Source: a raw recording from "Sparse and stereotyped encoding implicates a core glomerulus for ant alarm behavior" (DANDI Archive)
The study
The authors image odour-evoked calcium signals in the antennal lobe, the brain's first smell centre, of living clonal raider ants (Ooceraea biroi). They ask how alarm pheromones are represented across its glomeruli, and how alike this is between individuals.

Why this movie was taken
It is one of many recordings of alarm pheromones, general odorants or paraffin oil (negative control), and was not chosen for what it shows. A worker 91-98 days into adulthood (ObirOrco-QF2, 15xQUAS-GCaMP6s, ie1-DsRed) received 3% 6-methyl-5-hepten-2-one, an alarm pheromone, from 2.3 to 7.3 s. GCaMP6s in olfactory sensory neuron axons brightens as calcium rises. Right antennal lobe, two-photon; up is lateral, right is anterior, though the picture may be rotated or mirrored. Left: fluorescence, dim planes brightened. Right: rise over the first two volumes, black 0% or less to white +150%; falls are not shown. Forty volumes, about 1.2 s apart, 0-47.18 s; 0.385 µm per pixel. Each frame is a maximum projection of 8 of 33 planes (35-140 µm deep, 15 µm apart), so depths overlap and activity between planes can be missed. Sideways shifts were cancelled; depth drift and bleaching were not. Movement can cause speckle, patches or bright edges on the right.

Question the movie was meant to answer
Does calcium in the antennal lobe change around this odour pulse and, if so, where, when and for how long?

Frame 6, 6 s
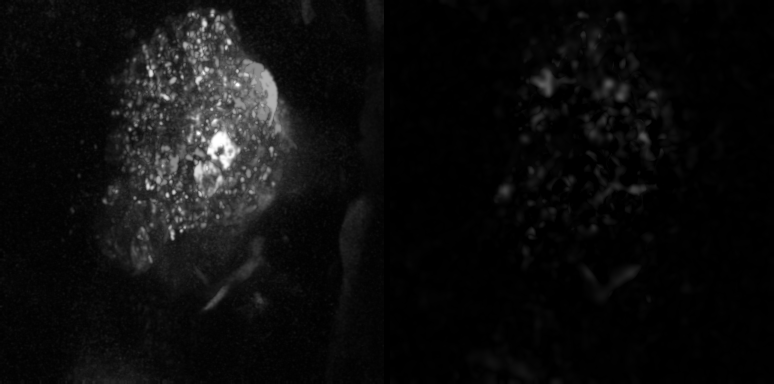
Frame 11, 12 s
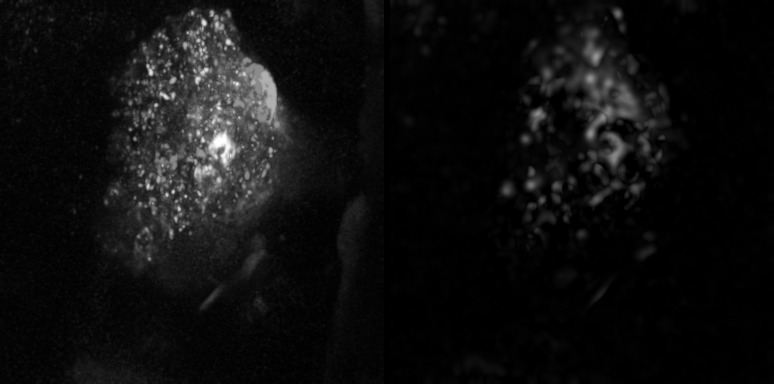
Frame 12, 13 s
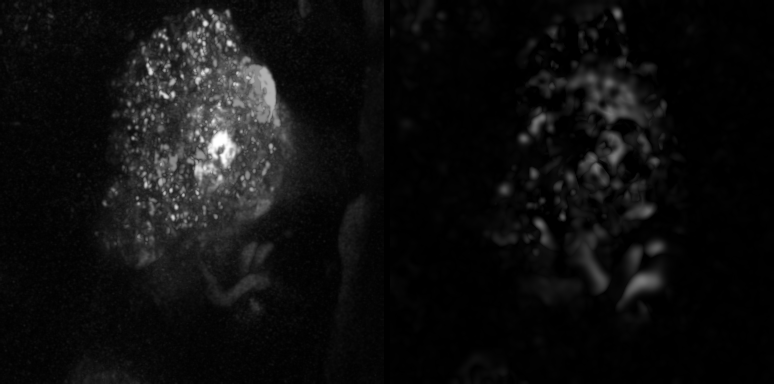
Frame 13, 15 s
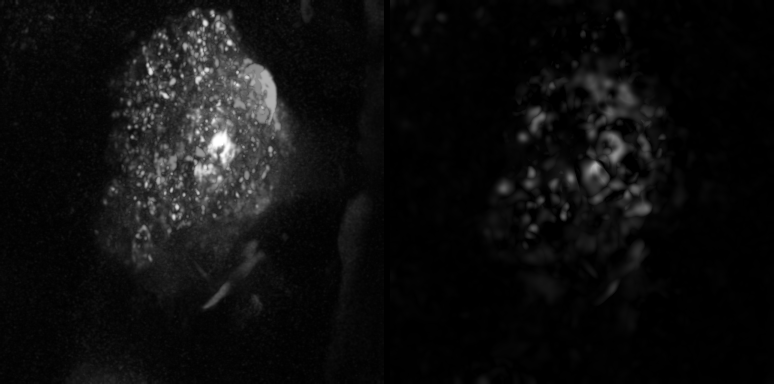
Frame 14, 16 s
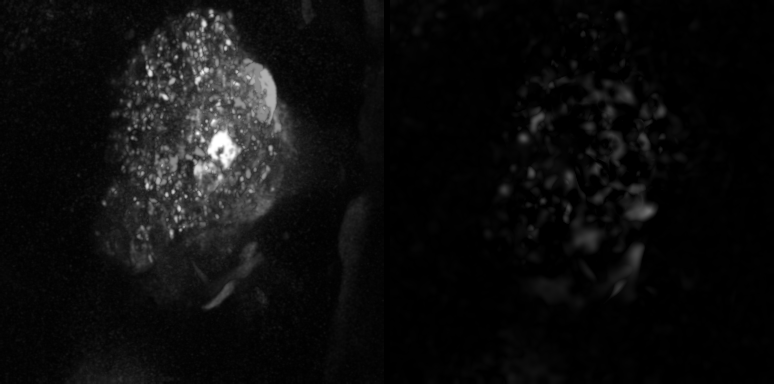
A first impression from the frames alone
A second odour-timed focus that outlasts the posterolateral response. The change map shows a compact rounded focus that is weak or absent through 4 s, appears by 5 s with the posterolateral patch and is clear at 6 to 8 s. It is still strong at 12 to 15 s, dims from 16 s and is nearly gone by 24 to 25 s. It is visible at 6 and 10 s, when the medial strand is straight, and at 7 and 13 s, when it is bent, so it does not simply follow the rocking. The notes grouped it with the posterior-edge spots and dismissed them because the brightest rose at 12 s, but this one rose earlier. Inference: it could be a slower sensory axon response in a second glomerulus, giving the alarm pheromone two decay times. Its boost at 12 to 15 s coincides with the large shift, so some of that part is probably movement. Its size could also suit one displaced punctum.

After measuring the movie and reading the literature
An edge glow not tied to the scent
In one ant, a small spot at the edge of the smell centre brightened during an alarm-scent pulse in 1 of 3 trials, and what looks like the same spot brightened more than 20 s after the scent in another trial, so a second, slower scent response is not shown.

The odour reading needs repeats, a paraffin oil control and the raw planes. The repeats came out against it, 0 of 2, and the other two could not be examined.

What is seen: in the main movie a small focus at the posterior edge brightens at frame 5, in the same volume as the posterolateral patch, and peaks at frame 6. After movement state is regressed out, its frames 5-8 excess is at the 99th percentile of 116 sites and first of 134 in a second version. Neither lobe nor edge picture changes measurably at this onset. It is not one punctum sliding sideways. So the first part is real.

The long tail is uncertain. Brightness dips to +0.20 at frame 9, returns to about +0.5 at frames 11-13 as the lobe shifts, and is at baseline by frame 15 (16.9 s), when the edge picture also changes. A corrected excess remains in frames 11-13, so movement may not be all of it. The posterolateral patch also decays slowly and reaches baseline about when the focus does. Two decay times are not shown.

In the 3% repeat of the same ant the posterolateral patch returns but the focus does not. In the 12% trial it is absent at odour time, yet a focus lights up at 30-39 s, over 20 s after the odour, without a change of scene. Local alignment places it within about 1 px of where this focus should be. These negatives are weak: the region is dimmer in the repeats, and an added 50% rise would sit inside odour-free fluctuations in the 3% repeat.

I therefore favour intermittent, untimed brightening of one edge patch (about 45%), over an odour response (about 30%) and local depth change (about 25%). This rests on two events in three trials of one ant. That the signal is calcium, and its cause, are untested. A projection of 8 planes 15 um apart could create or hide such a rise.

The source paper could not be read. By the two-trial rule in the group's follow-up, this focus would not count as a response. The nearest opened result is prolonged receptor-axon calcium in Drosophila; spontaneous activity is reported for pupae of this ant (abstract only). What is left as new is at most a possible untimed event in one adult. The decisive test is the raw planes of all repeats and the paraffin oil trial.

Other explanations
1. Odour-evoked sensory axon response in a second glomerulus, about 30%. For: onset with PL, top movement-corrected excess, several puncta brighten. Against: absent at odour time in 2 of 2 repeats, while PL repeats in the 3% trial (+0.20 at frames 6-7). The negative is weak: the region is dimmer there (25 and about 20-25 against 39), an artificial +50% added at frames 5-8 measured 0.42 (3%) and 0.48 (12%), and odour-free fluctuations reached 0.54 and 0.40. It would have been missable in the 3% repeat.
2. Local change of depth or focus, about 25%, mainly for the second bump and its end. For: bumps coincide with lobe shifts; correlation with the lobe change map 0.76 after frame 15; edge picture changes at frames 11-17; the region lost about 0.7 in frames 34-35 of the 12% trial during a lobe shift; neighbour (111,204) fades and neighbour (104,203) rises (+0.40 corrected). Against: first bump has no scene change and survives regression; the (111,204) fade does not reverse when the focus ends, so it does not track it; (104,203) could equally share the activity.
3. One punctum sliding sideways, <5%.
4. Bleaching or global display artefact: excluded for the first bump; lobe mean falls 86.8 to 79.6 while the focus rises.
Projection: each frame is a maximum over 8 of 33 planes 15 um apart, so a structure moving into a sampled plane can appear as a rise, and a real response between planes can be missed. The map uses only two baseline volumes and hides falls. The rise is also in the left panel, so it is not made by the map alone.

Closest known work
Nearest opened: PMC5960692, Drosophila receptor-axon calcium with on, off and prolonged responses by glomerulus. Same: axon calcium outlasting odour. Differs: species, odours, pooled over animals; here one event in one ant.
PMC11265976 (opened): same species, indicator and methods; sparse alarm pheromone responses and six focal glomeruli with mean time courses. Differs: 4-methyl-3-heptanone and 4-methyl-3-heptanol; no posterior-edge event in the passages read.
PMC13733831 (abstract only): spontaneous calcium transients in sensory neurons of developing O. biroi pupae. Differs: pupae, not a 91-98 day adult.
PMC3499765 (search opening only): Drosophila sensory neuron dynamics depend on receptor type.
PMC9941220 (opened by word search): only references returned.
Left as new: at most a possible untimed event in an edge patch of one adult ant.

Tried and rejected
My first draft favoured depth movement and called the finding an artefact; a check (no scene change at first onset or at the 12% event, and local alignment of the two foci) moved the weight to untimed brightening. Whole-lobe correlation matching was replaced by regression. The medial patch at (217,86) failed as a positive control, with no clear fluorescence rise. A ring at (130,203) showed no clear late step in fluorescence. A late residual in the 3% repeat at (117,198) had no matching focus on the map. The best-centre search in a check gave a meaningless 50.33 in the 12% trial (near-zero baseline) and 0.33 at a dim corner in the 3% repeat, within its odour-free range; neither is used. The post-odour posterior spot in ant 15997050 could not be matched to this site.

